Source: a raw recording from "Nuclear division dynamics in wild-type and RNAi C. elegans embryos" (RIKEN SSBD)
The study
A collection of 3D time-lapse DIC recordings of early C. elegans embryos, either wild type or with one gene silenced by RNAi, made to measure nuclear division dynamics.

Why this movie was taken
It is one recording of many, not chosen for what it shows, and may be uneventful. It films one embryo after RNAi of F35G12.8, which the record calls sms-4; this sequence is usually annotated smc-4 (a condensin subunit), so the record's name may be a typing error. The record also lists another embryo with the same RNAi and four wild-type (N2) embryos. Imaging is label-free DIC: no fluorescent marker, and grey levels reflect optical gradients. The six panels are six focal planes of the same embryo, 3.5 µm apart, in reading order, so a nucleus can pass from one panel to the next. Scale 0.158 µm per pixel. There are 178 frames, 40 s apart, from 0 to 118.0 min; time since fertilisation is not recorded and anterior is not marked. Frames were shrunk and each divided by its median brightness, so overall brightness changes are not meaningful. 26 frames are missing and appear black.

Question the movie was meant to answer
How do the nuclei behave and divide over time in an early embryo with this gene silenced, and does this differ from wild type?

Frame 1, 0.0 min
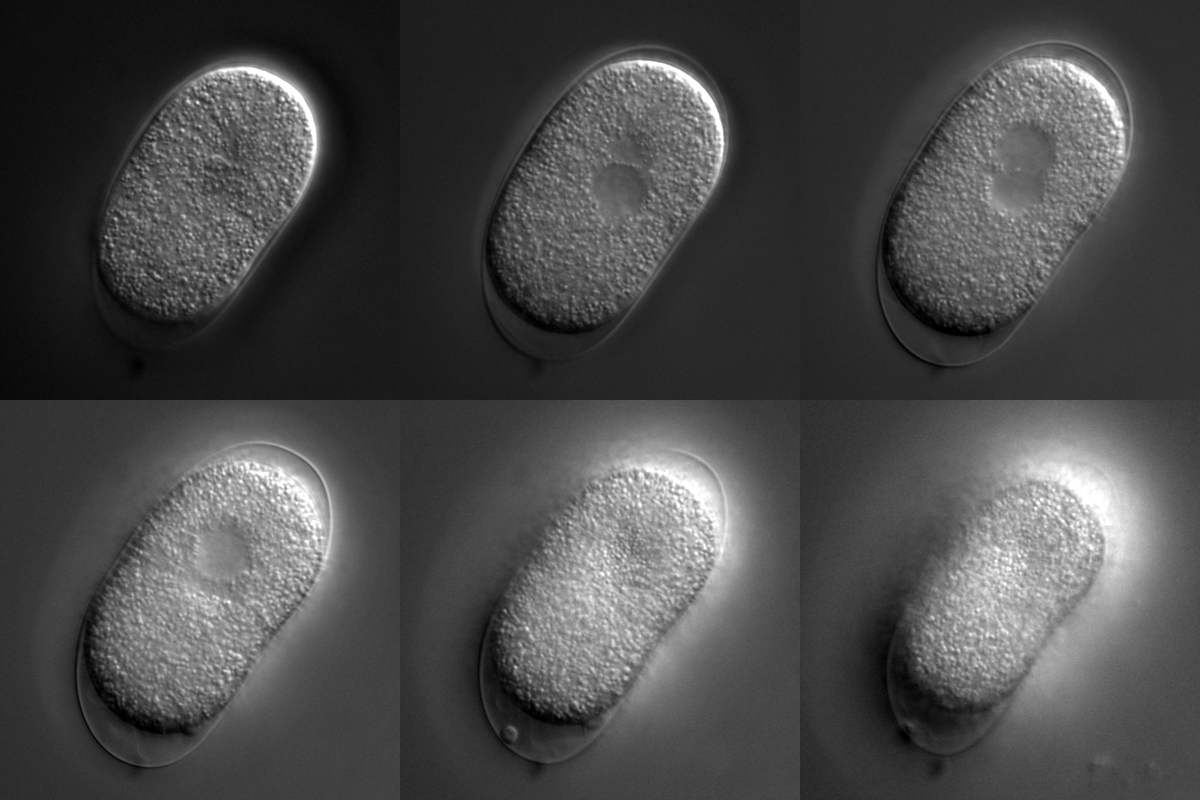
This is a one-cell *C. elegans* zygote at pronuclear meeting, before its first mitosis. Yolk granules and other organelles roughen the cytoplasm in DIC but are excluded from the two pronuclei, which therefore stand out as smooth discs. They abut off-centre in the mid-planes; each is sharpest in a different plane, so the pair is tilted in depth. Both outlines are still round, so the nuclear envelopes appear largely intact.

In wild type, the oocyte pronucleus migrates along sperm-derived microtubules to meet the sperm pronucleus in the posterior half. The pair then centres and rotates, and a posteriorly displaced spindle divides the zygote into a larger AB and smaller P1. The end nearer the pronuclei is therefore probably posterior. A small body beneath the eggshell at the opposite end, probably a polar body, supports this. The shallow dent in one flank may be a relaxing pseudocleavage furrow.

If the target is SMC-4, RNAi should deplete condensin, the complex that compacts mitotic chromosomes and helps sister chromatids separate. Other work predicts chromatin bridges and misshapen or unequal daughter nuclei, while spindle and cytokinesis machinery may keep cycling. Nothing abnormal is evident yet: meeting depends mainly on microtubules and dynein, and DIC does not resolve the chromosomes' condensation.

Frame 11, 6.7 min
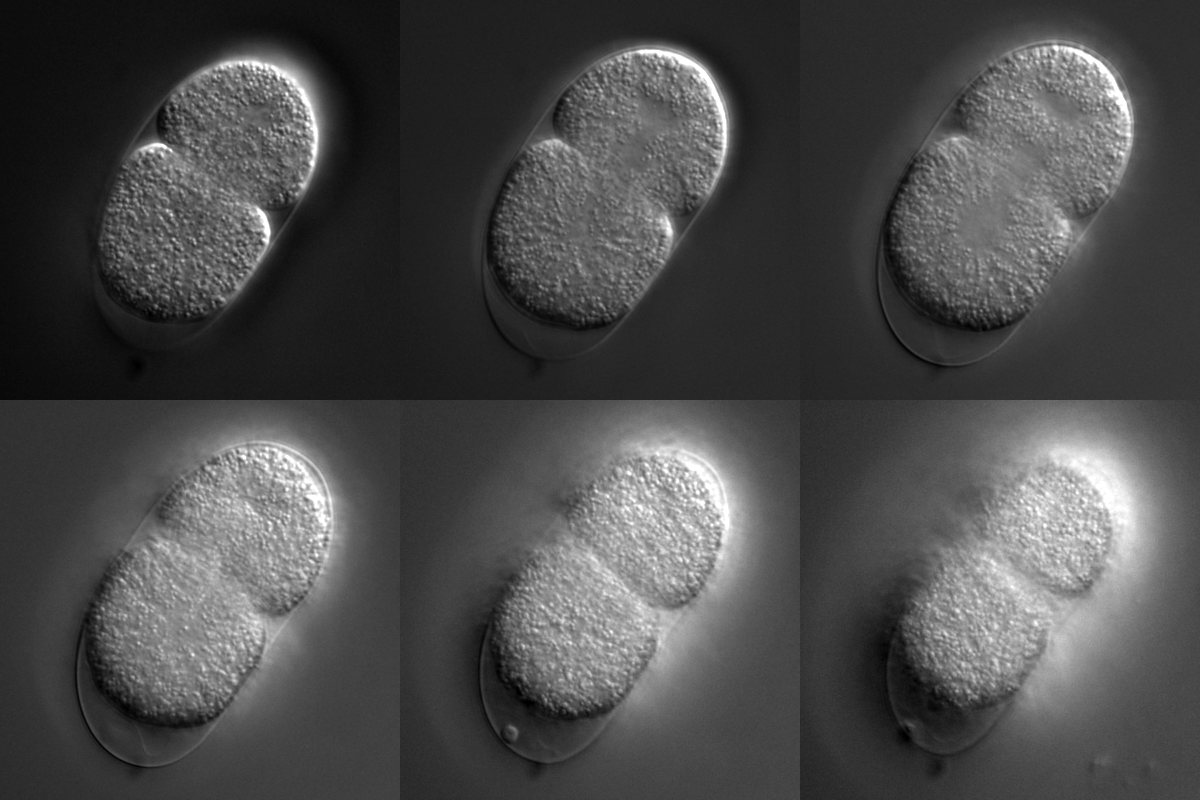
The zygote has gone through its first mitosis and is now finishing an unequal cleavage. The pronuclei moved toward the cell centre by 1.3 min, and their outlines faded from 2.0 min, consistent with nuclear envelope breakdown. A granule-free spindle region then lengthened along the long axis by 4.7 min. At 5.3 min the cortex indented on both flanks, probably through actomyosin contraction cued by the anaphase spindle, and the furrow is now deep. The old flank dent smoothed out first, supporting a relaxing pseudocleavage furrow.

The cell on the polar-body side is larger, supporting its identity as AB and the other as P1. Granules radiate around a clear centre in AB, reflecting astral microtubules, while P1's clear zone is broader and flattened across the axis, as is usual for the wild-type posterior aster.

Spindle elongation, polarity and furrowing therefore appear intact. Condensin loss is not excluded: DIC does not resolve chromatin in the midzone, and no daughter nuclei have formed visibly yet, so their shape and separation are the informative readout to come.

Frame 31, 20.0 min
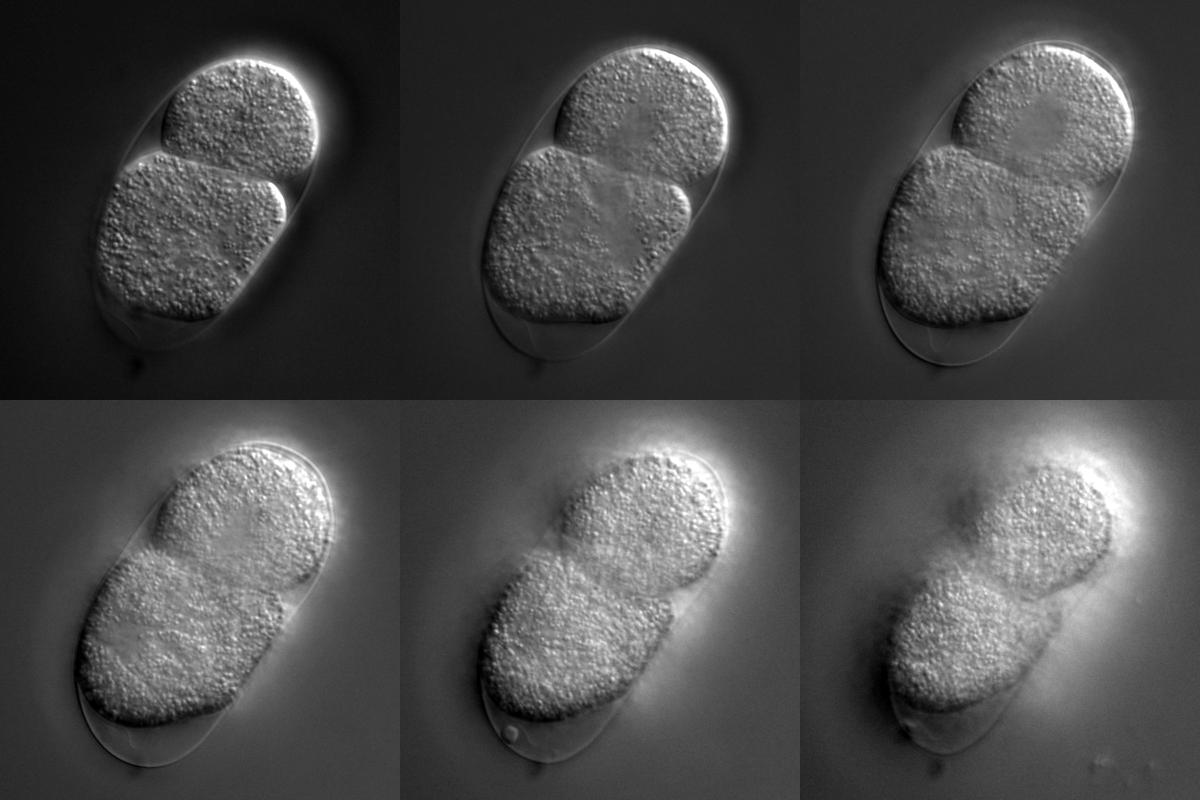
The embryo has completed the first division and entered the second round of mitosis, with AB ahead of P1, but the daughter nuclei re-formed in the wrong place. By 8.7 min a continuous boundary separates the daughters. Granule-free areas lie against both sides of it at 11.3 min and round up by 14.7 min into two outlined nuclei still pressed to the cleavage plane, their centres only 10–11 µm apart at 12.7–16.0 min. In two N2 embryos imaged the same way the two-cell nuclei stand 21–25 µm apart, each well inside its own cell. Sister chromatin bridged through the cleavage plane would hold nuclei there, and massive anaphase bridging is known after smc-4 RNAi (PMC4521082). DIC resolves no bridge, so the tether itself is inferred.

The P1 nucleus then moves back toward the middle of its cell by 17.3–18.0 min, while AB's stays near the boundary until it breaks down. By 18.0 min AB shows separate clear zones in different planes, probably spindle poles or asters. At 20.0 min AB has broadened across the embryo, consistent with anaphase elongation of a transverse, tilted spindle. P1's nuclear outline has softened, suggesting that its envelope is breaking down.

AB leads P1 in wild type too, so this asynchrony is preserved, and the segregation defect has not stopped the cycle.

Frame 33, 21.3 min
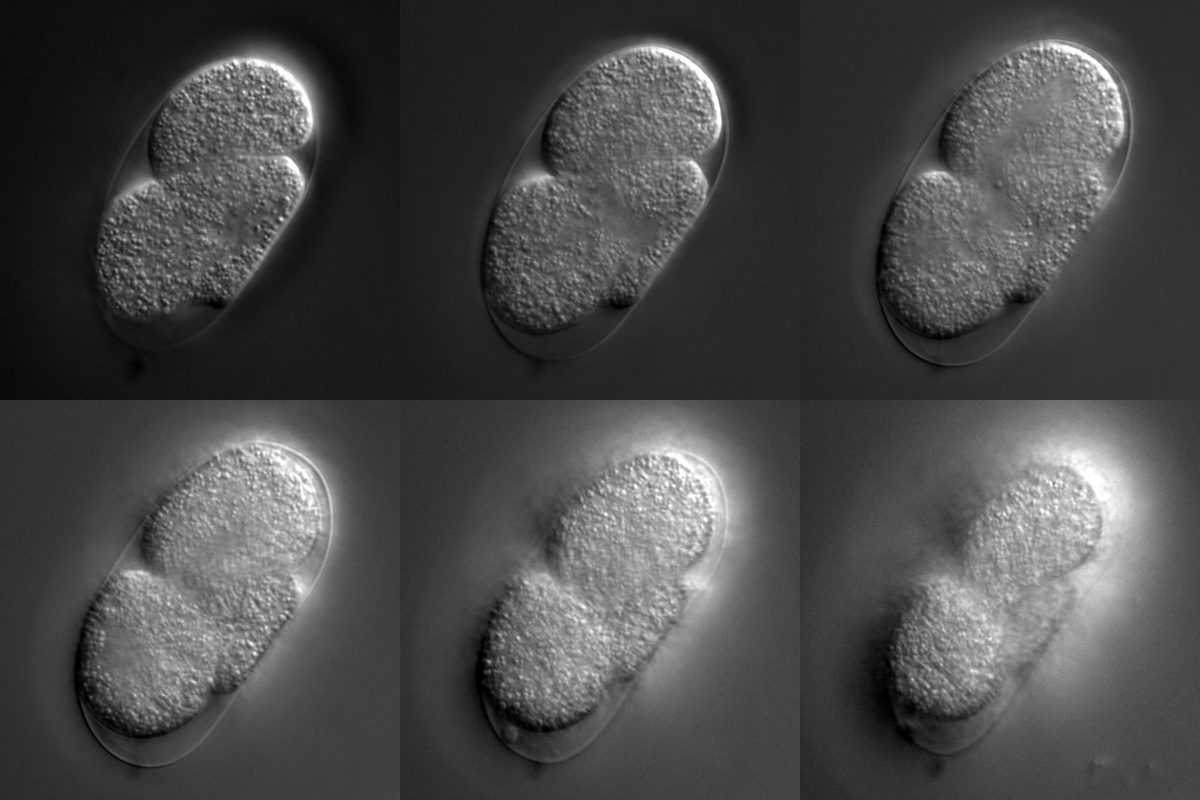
AB has started cytokinesis while its dividing body skews inside the eggshell. AB's anterior surface flattens obliquely at 20.7 min, then by 21.3 min a notch cuts into it near one flank, probably as spindle-cued actomyosin contracts the cortex. One prospective daughter extends toward the anterior pole and the other is pushed back along the opposite flank beside P1. These are probably ABa and ABp. In wild type the transverse AB spindle likewise skews because the elongating cell lacks room across the egg, and the placement of ABp marks the future dorsal side. The furrow is not yet visibly complete.

P1's rounded clear area has become an oblique, granule-poor band running roughly toward AB as the cell elongates. This fits a mitotic spindle along the long axis, though anaphase is not certain.

AB still leads P1, and spindle orientation and furrow initiation appear preserved. No chromatin bridge is resolved; the daughter nuclei will be more informative.

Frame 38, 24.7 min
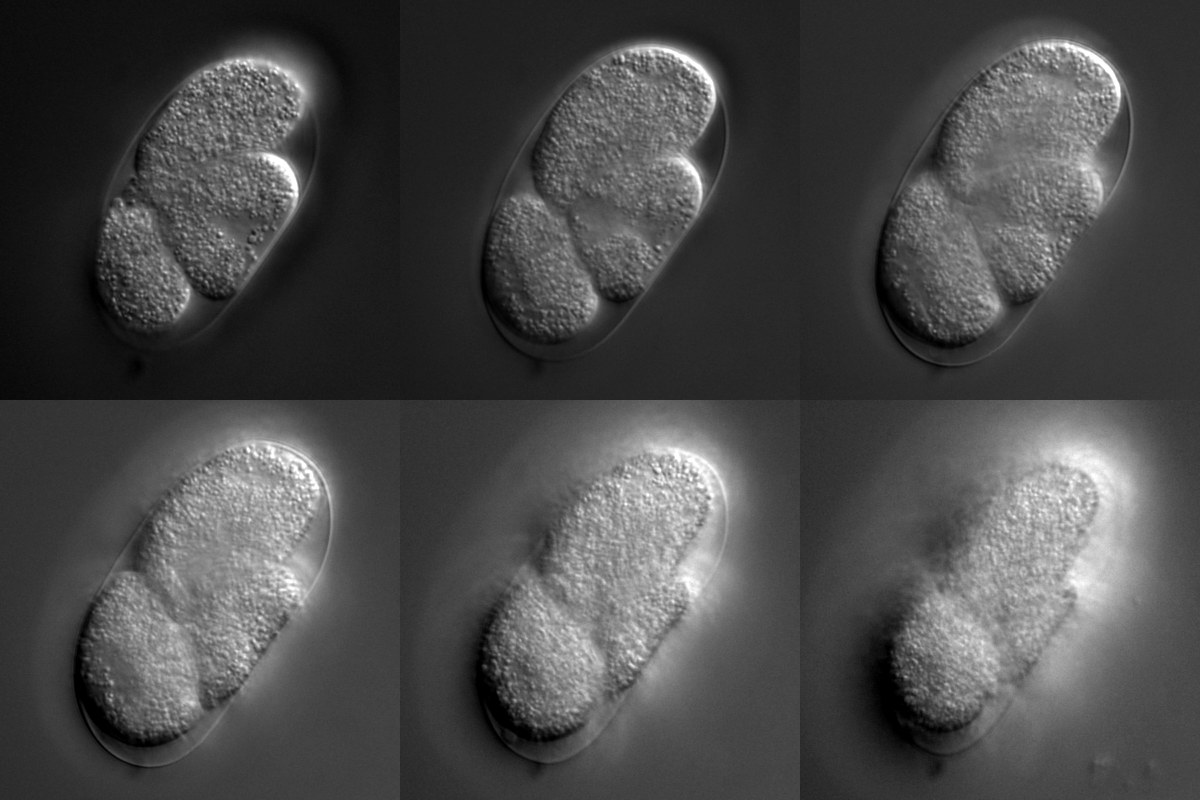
AB has finished cleaving while P1 elongates into anaphase. The AB furrow advances mainly from the anterior notch: shallow at 22.0 min, it is a deep cleft at 22.7 min, and by 24.0 min a boundary separates ABa from ABp in the upper mid-planes. This one-sided closure fits a contractile ring ingressing faster on one side, as wild-type embryos often show.

P1 lengthens obliquely, its anterior end advancing along the flank opposite ABp and displacing ABa forward. Clear zones now lie near both its ends, the posterior one flattened across the axis, probably separated spindle poles with the same posterior aster shape seen in the zygote. P1's anterior end is thus positioned to become EMS, the ventral cell, but no definite P1 furrow is visible.

ABa holds an elongated clear area and ABp one near the cell contacts, but neither shows a sharply outlined nucleus. Condensin depletion need not block furrow closure, so chromatin bridges remain untested.

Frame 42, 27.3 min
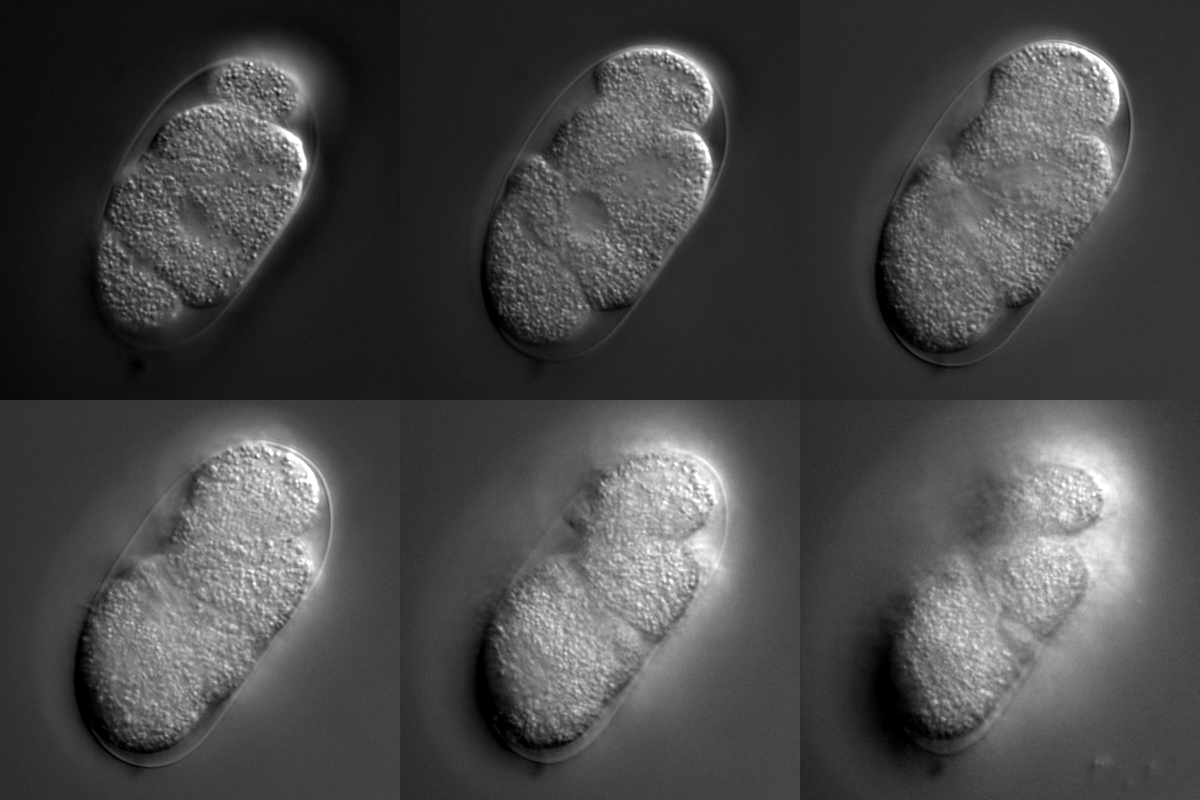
P1 has cleaved, giving a four-cell embryo. At 25.3 min P1 is still one elongated body, but by 26.7 min a constriction sets a cap of cytoplasm apart at the posterior end, and a boundary is present in several planes. The cap is probably P2 and the more anterior daughter EMS. P2's profile looks smaller in most planes, consistent with the posteriorly displaced spindle of a polarised P1. The cells also shift against one another within the shell, so their profiles change between planes.

ABp, meanwhile, has probably rebuilt its nucleus: a diffuse clear area near its contact with ABa condenses into a compact, outlined oval by 26.7 min. It remains against that contact at 27.3 min. A chromatin bridge could tether it there, echoing the nuclear positions after the first division, but incomplete recentring could look the same. ABa shows only a streaky granule-poor area near the contact, so the sister nuclei cannot yet be compared. Cytokinesis continues in both lineages, leaving any condensin defect unresolved.

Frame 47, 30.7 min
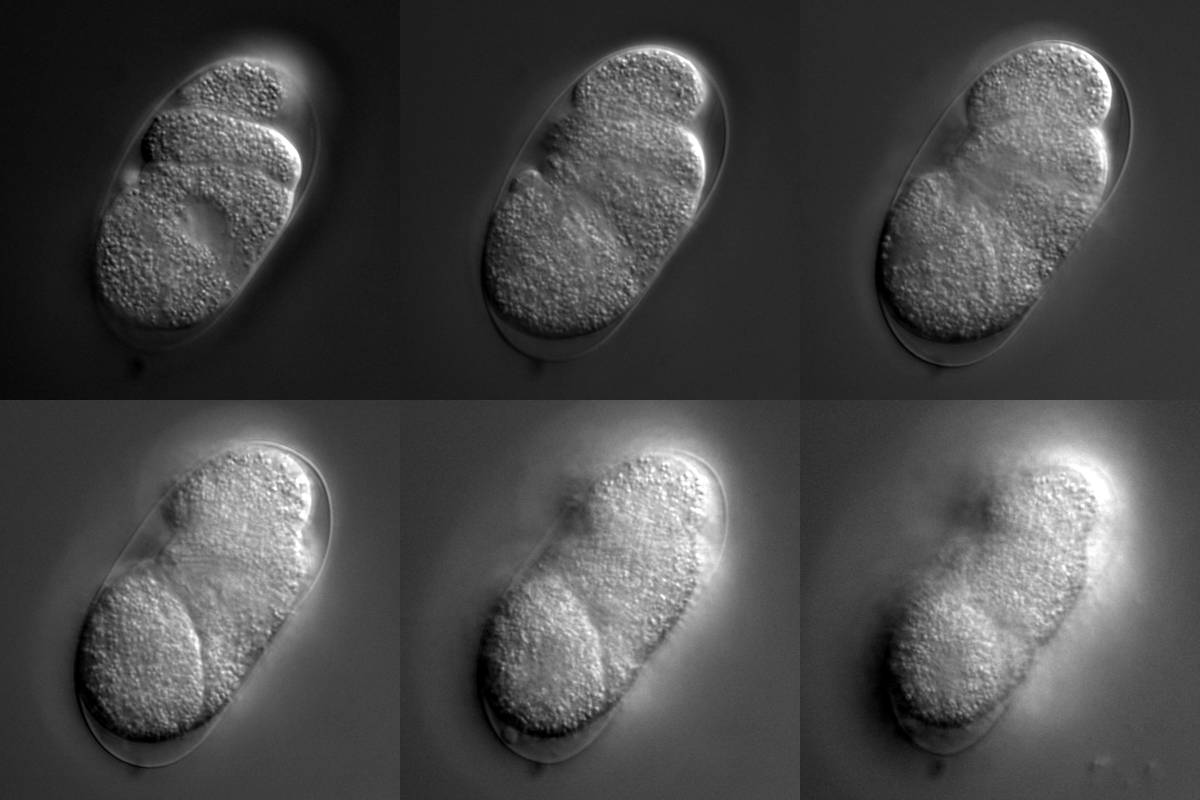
The four cells are rearranging within the eggshell, with no new division visible. At 27.3 min ABp and ABa met across the upper planes. By 29.3 min that boundary is lost there, and ABp seems to extend over the anterior end, while a sharp curved edge outlines ABa in deeper planes. The pair has therefore probably rolled or slid in depth, driven by cortical tension, adhesion and the confining shell; furrow regression is less likely because the deeper boundary sharpens.

The P2–EMS furrow is a different case. EMS becomes a distinct band between P2 and ABp in the uppermost plane, but in the deepest planes the notch that parted P2 from EMS at 27.3–28.0 min is shallow from 28.7 min and no boundary replaces it. The cells may be flattening together after cytokinesis, or the P1 furrow may be reopening from that side.

ABp's nucleus passes into the uppermost plane and enlarges, consistent with interphase growth. By 30.7 min its outline is softer and a granule-poor area trails from it, which could be an irregular nucleus, a centrosomal zone or early envelope breakdown. No outlined nucleus is resolved in ABa, EMS or P2, whereas an N2 embryo imaged the same way shows one in each cell at this stage. Unequal chromatin inheritance would fit condensin loss, but blur in the deeper planes could hide some.

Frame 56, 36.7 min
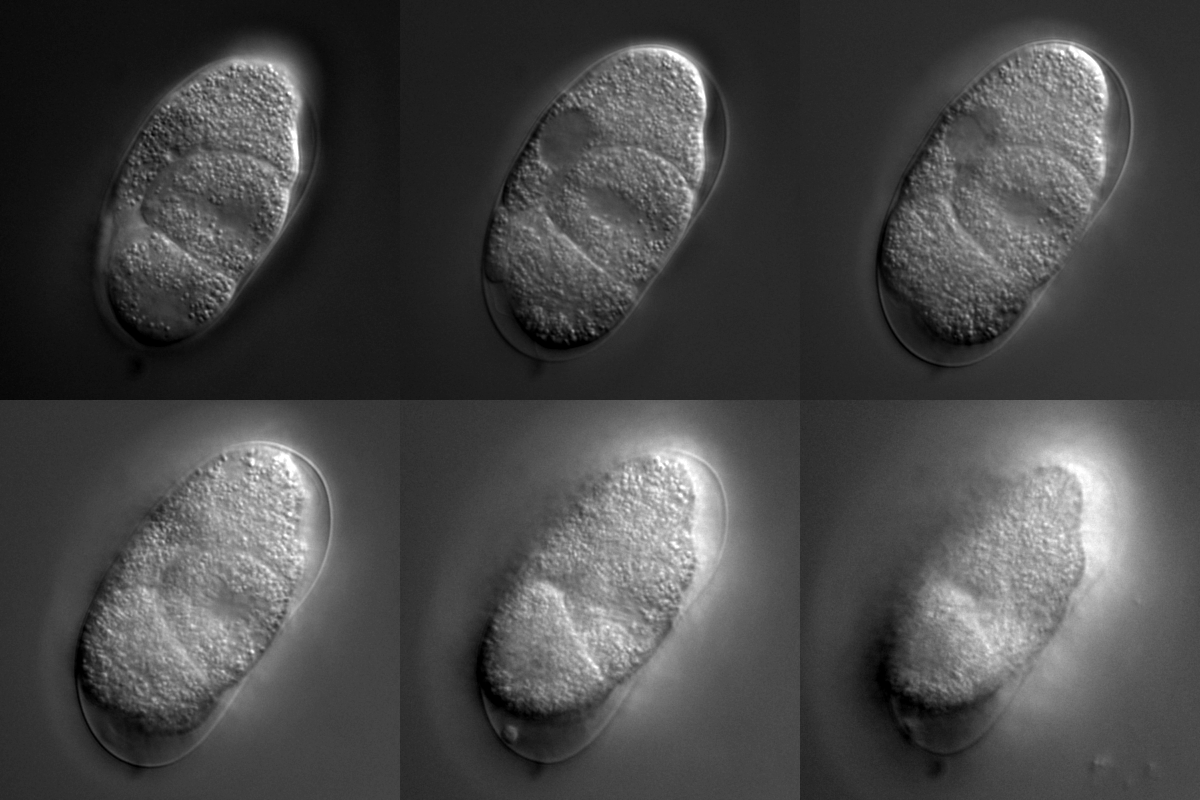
P1's cleavage has probably failed: EMS and P2 now look like one cell. Their boundary, already unclear in the deeper planes, lasts longest in the uppermost one, is faint there at 31.3–32.0 min and is gone by 32.7 min, as the notch beside it smooths. At 36.7 min the posterior cytoplasm is continuous in every plane. Loss spreading through the depth of the embryo is what a reopening furrow would give. Chromatin trapped in the furrow is a known cause of failed cytokinesis in other cells (PMC8160109), although none is resolved here and EMS slipping behind P2 is not fully excluded. One smooth-edged nucleus grows in this region from about 33 min and appears near the flank in the upper planes at 36.7 min, probably carried up by rolling because the shell stays in focus. No second nucleus is resolved beside it.

ABp becomes a lens in the middle, bounded anteriorly by an oblique contact with ABa, which again reaches the upper planes. ABp's clear area stretches into a diffuse, spindle-shaped band without an outline, consistent with a spindle forming after envelope breakdown, and ABa holds a similar diffuse clear area. The AB cells are therefore probably in mitosis ahead of the P1-derived cell. No new furrow is evident in ABa or ABp.

